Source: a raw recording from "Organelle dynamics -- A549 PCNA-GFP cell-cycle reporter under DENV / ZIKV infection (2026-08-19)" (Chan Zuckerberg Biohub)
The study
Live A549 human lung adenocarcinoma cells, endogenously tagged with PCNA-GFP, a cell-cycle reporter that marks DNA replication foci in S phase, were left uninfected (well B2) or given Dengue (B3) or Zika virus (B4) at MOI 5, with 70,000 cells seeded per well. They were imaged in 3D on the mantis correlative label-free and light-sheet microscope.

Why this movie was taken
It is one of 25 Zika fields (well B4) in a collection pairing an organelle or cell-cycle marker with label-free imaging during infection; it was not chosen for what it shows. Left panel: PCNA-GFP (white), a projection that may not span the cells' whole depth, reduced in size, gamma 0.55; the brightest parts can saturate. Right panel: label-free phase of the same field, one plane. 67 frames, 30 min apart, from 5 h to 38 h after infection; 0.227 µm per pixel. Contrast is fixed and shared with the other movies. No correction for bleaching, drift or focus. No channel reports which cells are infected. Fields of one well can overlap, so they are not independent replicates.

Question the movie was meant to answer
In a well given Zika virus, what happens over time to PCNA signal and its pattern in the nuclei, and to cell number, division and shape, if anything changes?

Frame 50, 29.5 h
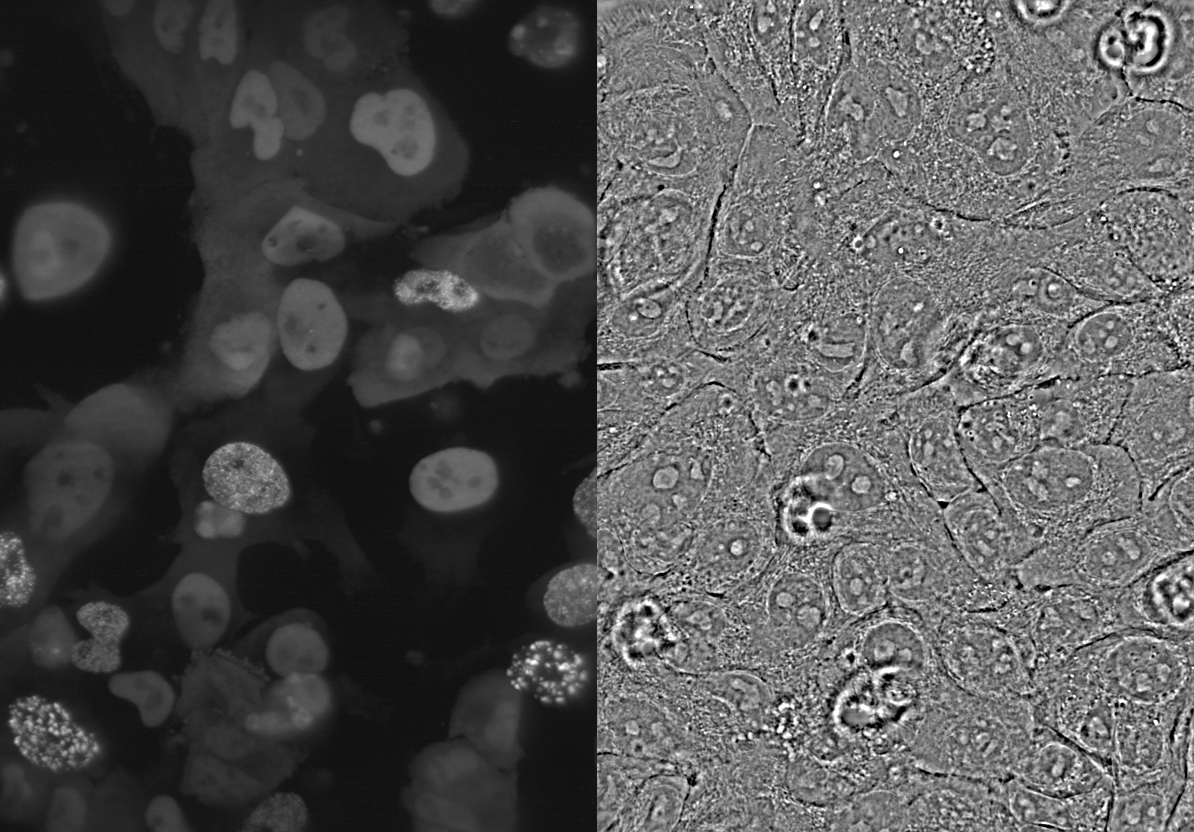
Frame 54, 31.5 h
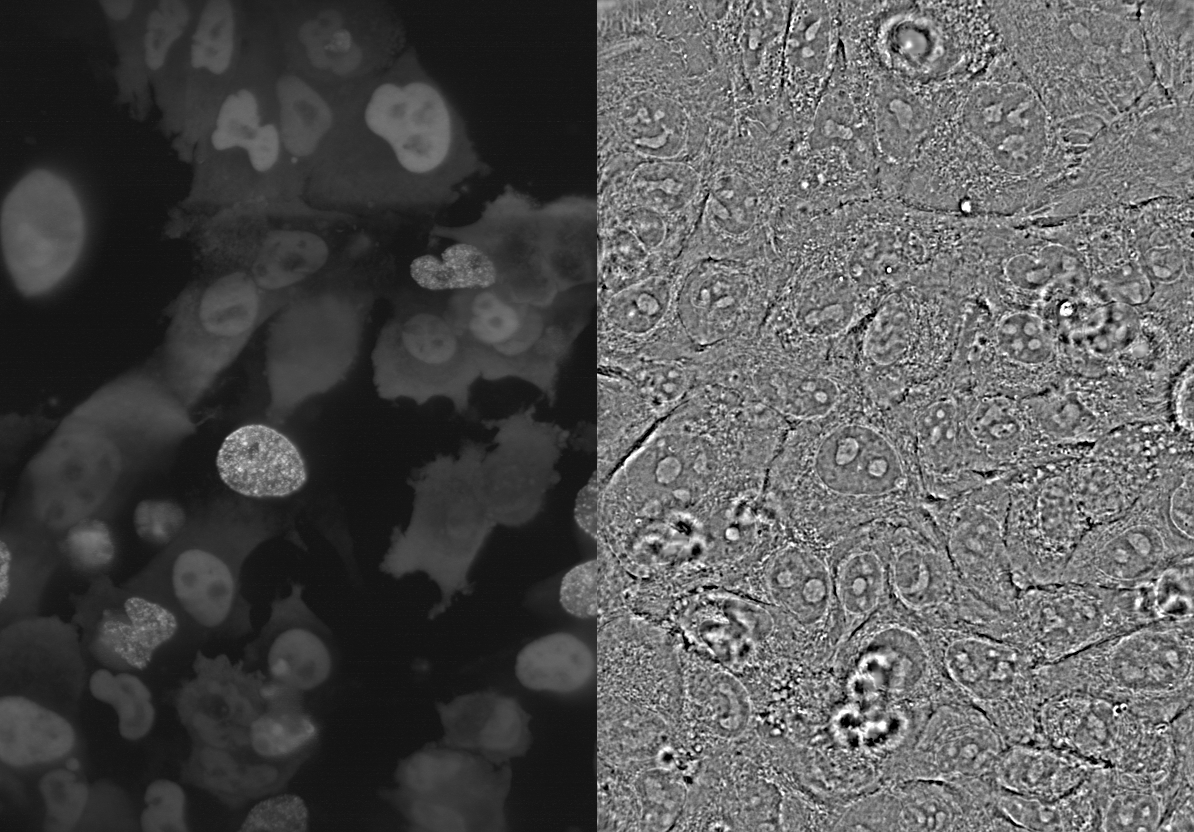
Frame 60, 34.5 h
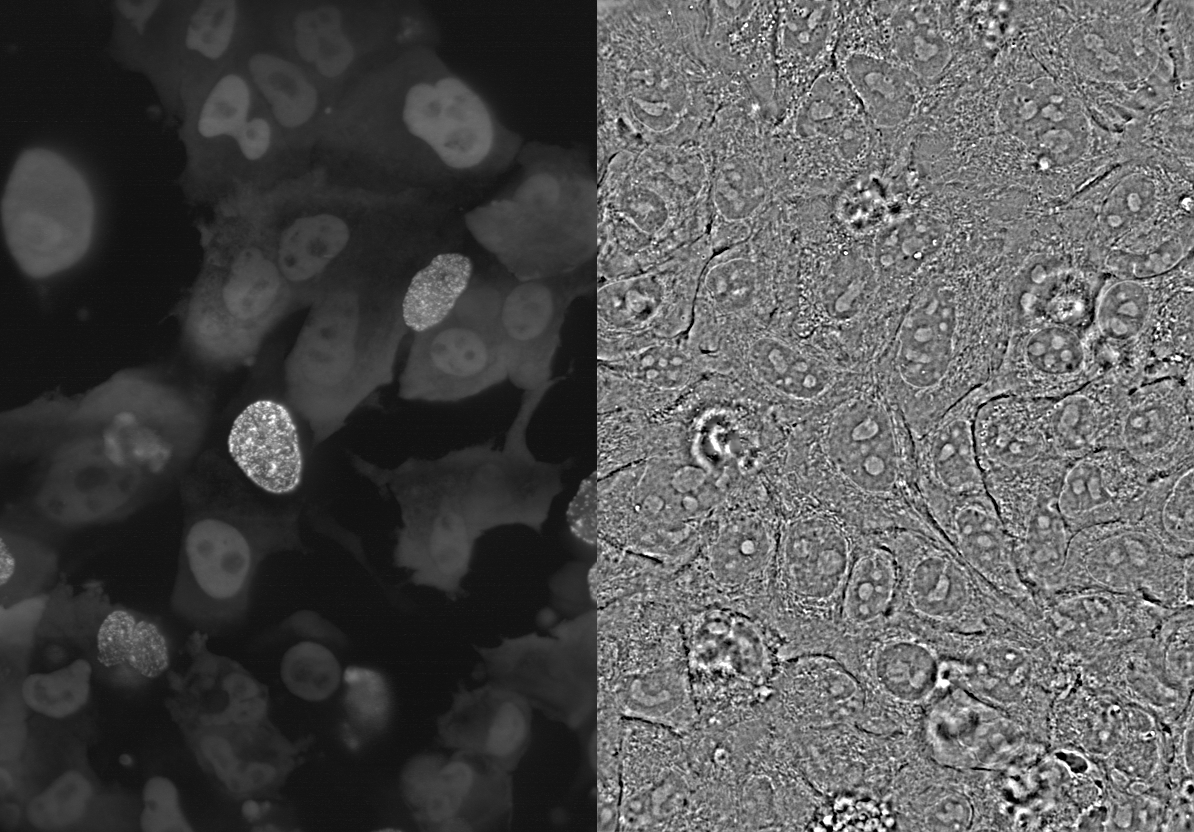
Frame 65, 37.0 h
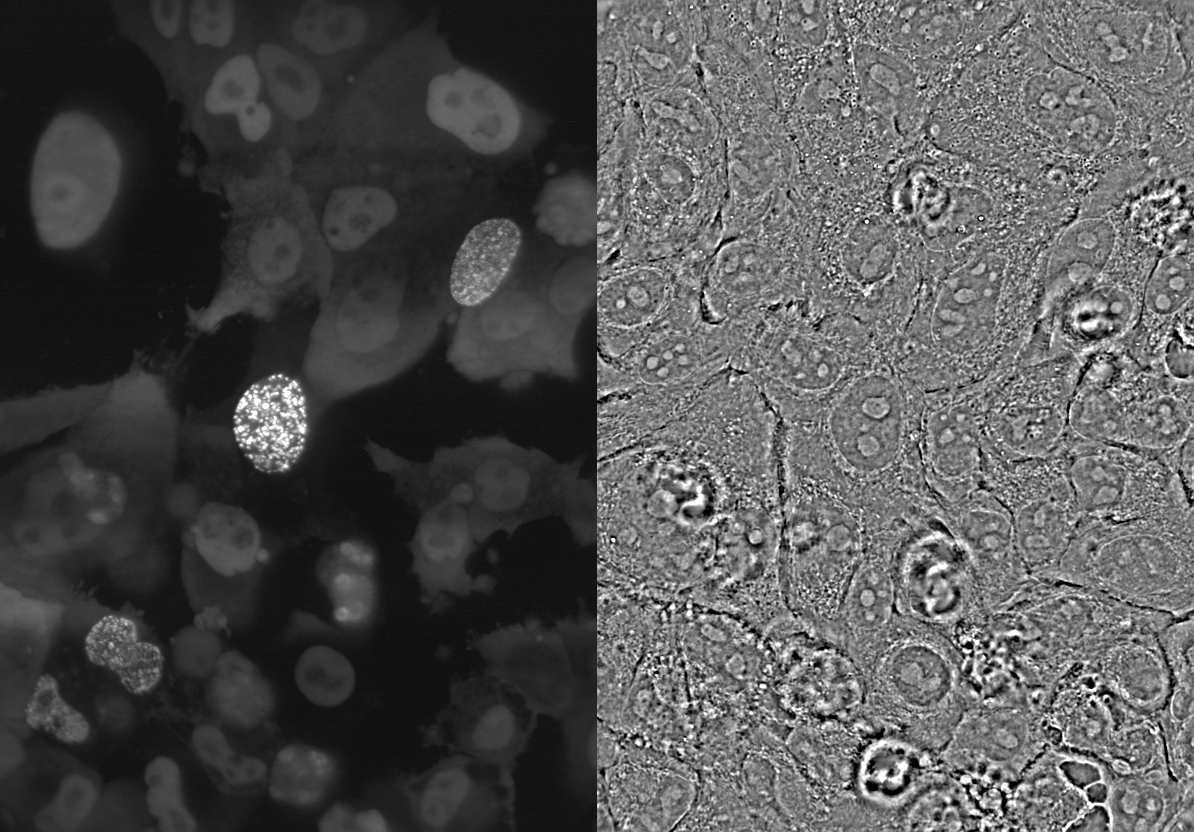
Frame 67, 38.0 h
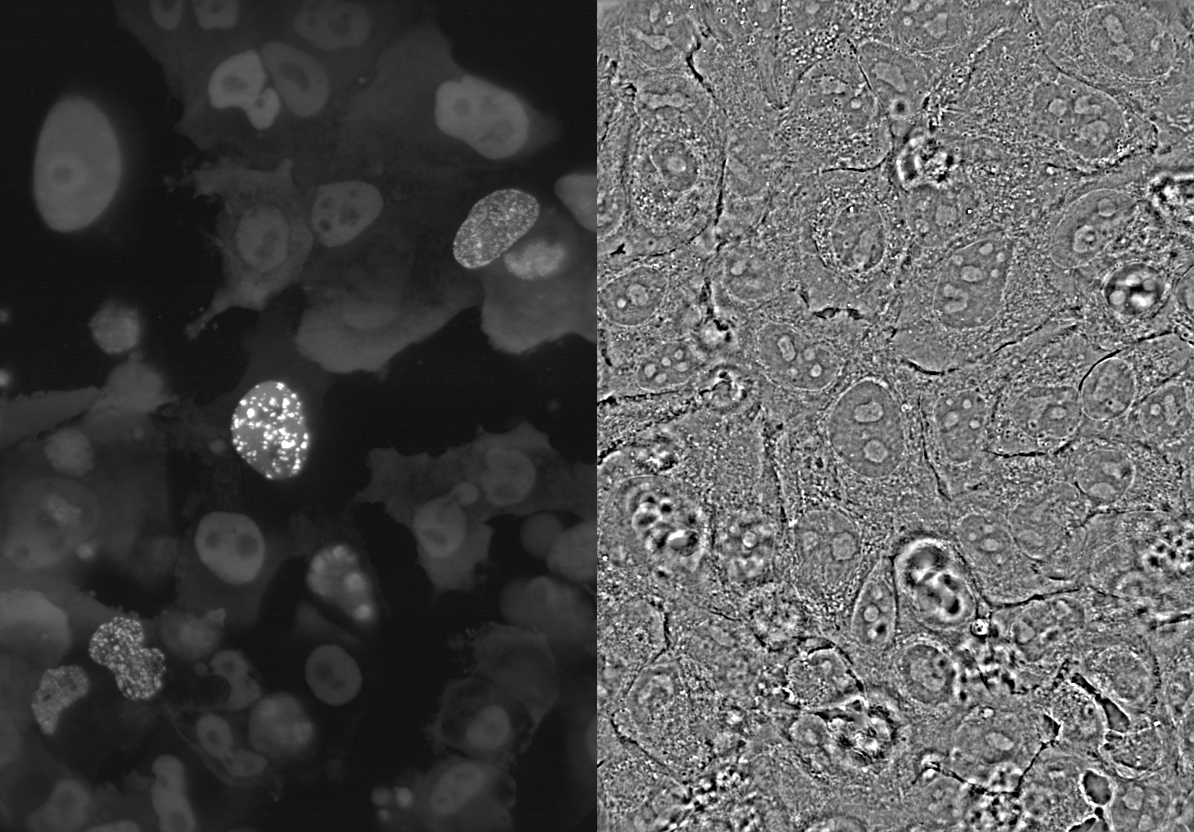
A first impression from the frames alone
Late-born daughters may take much longer to rebuild nuclear PCNA. Daughters born earlier show modest nuclear PCNA about 1.5-4 h after division. A daughter of the 29.0 h division has a nucleus dimmer than its cytoplasm at 29.5-30.0 h and shows no concentrated nuclear PCNA through 35.0 h. The star-shaped cell left by the 31.0 h division shows none through about 35 h and only a faint nucleus near the end. PCNA normally re-enters after the nuclear envelope reforms, so the lag could mean slower import, little new synthesis in a G1 cell heading for quiescence, or a late infection effect on nuclear transport. The number of daughters is small.

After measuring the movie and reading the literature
Some new daughter nuclei refill with PCNA slowly
In one crowded field from a Zika-treated well, 5 of 7 measurable divisions gave daughters slow to concentrate the replication protein PCNA in their nuclei, against 2 of 18 uninfected divisions, but the slowness starts early, is absent from a second Zika field (0 of 9), and could come from crowding or optics instead of the virus.

PCNA spreads through the cytoplasm at division and must return to the new nuclei. The first reader proposed that late-born daughters in this Zika-well movie take much longer. Three tests that claim needs are missing: a density-matched uninfected field, a mark of infection, and raw 3D signal. A fourth, repetition in another Zika field, came out against it (0 of 9).

Something real remains. In 2 daughters, phase shows an outlined nucleus with nucleoli while PCNA is no higher than in the cytoplasm. One stayed at 0.58-0.87 from 24.0 to 27.0 h and reached 1.14 at 27.5 h. The other was 0.77-0.83 at 32.0-32.5 h, near 1.1 to 34.5 h, then 1.58 at 35.0 h. A wider cytoplasm ring shortens the second delay (1.26 at 33.5 h).

Other details need correction. The sister of the second nucleus refilled by 2 h. The dark areas in the 29 h daughters are not safely nuclei. Daughters of the 8.5 h and 11.5 h divisions were already slow, those of the 5.5 h and 19.0 h divisions were not, and the 23.5 h births the reader used as normal contain the slowest tracked nucleus.

With one local measure throughout and insecure nuclei excluded, 5 of 7 main-field divisions were slow at 1-1.5 h, against 2 of 18 uninfected, 1 of 6 Dengue and 0 of 9 in the second Zika field. Main against uninfected gives p=0.025, but 0.064 and 0.065 at 2 and 3 h. Cells in a field are not independent, placement was unblinded and the cut-off was chosen afterwards. The decline with birth time is significant only in uninfected cells (rho -0.75, p=0.0003; main p=0.15).

The cause is untested. The main field is crowded, whereas the uninfected and second Zika fields have empty areas early; the equally textured Dengue field argues against crowding alone. If import were merely slow, PCNA should remain in the cytoplasm, yet cytoplasmic signal was lower than in uninfected daughters (0.50 vs 0.67 of metaphase at 2 h, p=0.012). The projection, which may not span the cells, could therefore have produced part or all of the field difference. It explains the 2 tracked nuclei less easily, since they stay in the phase plane, and near the first one S-phase foci keep their contrast.

Low nuclear PCNA in early G1 is known (PMC5464964), and Zika is reported to alter nucleoporins (PMC7354628). What is left as new is small: 2 nuclei that held little PCNA for hours.

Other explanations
1. Optics or projection alone: about 30%. For: the projection may not span depth; nuclear signal relative to metaphase is low (0.74 vs 1.39) without a cytoplasmic gain; whole-field fluorescence contrast falls in frames 45-58 (confounded by S-phase content). Against: two nuclei stay in the phase plane throughout; S-phase focus contrast near the 23.0 h daughters did not fall in frames 37-46 (0.26-0.35). Near the 30.5 h daughters it was 0.13-0.20, with too few pixels in frames 52, 58 and 59, so focus there is only partly checked. Needs raw 3D data.
2. Infection slows import or nuclear rebuilding: about 12%. For: the field is from a Zika well; flaviviruses alter nucleoporins (PMC7354628). Against: 0 of 9 in the other Zika field, slow cases by 8.5 h, no cytoplasmic excess. Needs an infection marker and import reporter.
3. Lower PCNA amount in G1 cells leaving the cycle: about 8%. For: low nuclear and cytoplasmic signal. Against: loss alone does not put N/C below 1. Synthesis was not measured.
4. Mistaken nucleus: about 5% for the whole set, likely for the 29 h daughters. An uninfected daughter (34.5 h) has a dark centre that in phase is a granular patch. It does not explain the 2 tracked nuclei.
5. Late-onset effect specific to Zika: not supported; the late trend is significant only in uninfected cells.

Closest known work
Nearest opened: PMC5464964 (passages). Tagged endogenous PCNA moves to the cytoplasm at nuclear envelope breakdown, nuclear level stays low for 8-10 h after mitosis, then rises about two-fold; it falls in quiescence. Same: low nuclear PCNA in early G1. Left as new: nuclei at or below cytoplasmic PCNA for about 1-4.5 h after division, seen securely in 2 cells.
PMC7354628 (opened, passages): Zika and Dengue reduce nucleoporins (TPR, Nup153, Nup98 for Zika at 24 h). Same: a possible route to poor import. Differs: no mitosis or PCNA in the passages read.
PMC5180086 (abstract only): Zika causes abnormal mitosis in neural progenitors; no PCNA refill.
PMC8219688 (abstract only): lowering gamma-tubulin reduces nuclear PCNA; no infection.
PMC12284375 (abstract only): density moves HINT1, a different protein, out of the nucleus; analogy only.

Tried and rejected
Automatic metaphase detection gave no output; divisions were listed by eye. Left out of ratios: the metaphases at frames 28 and 38 (overlap), 51 (no clear anaphase) and, in the second Zika field, 2 (not cropped) and 56 (nucleus not secure); some daughters at edges were not scored. Frames 48 and 55 in the main field were excluded from the repeat count because their nuclei are not secure. One misplaced Dengue seed (0.06) was removed. First points mix 1 h and 1.5 h. Limited to exactly 1 h, the main field has 5 divisions (2.36, 1.21, 0.84, 0.95, 1.10) and uninfected 18 (1.10-2.90). N/C did not clearly follow cytoplasmic brightness (rho -0.28, p=0.08). The phase-texture score is a rough density proxy, not a cell count. The 1.3 cut-off was chosen after seeing the data.

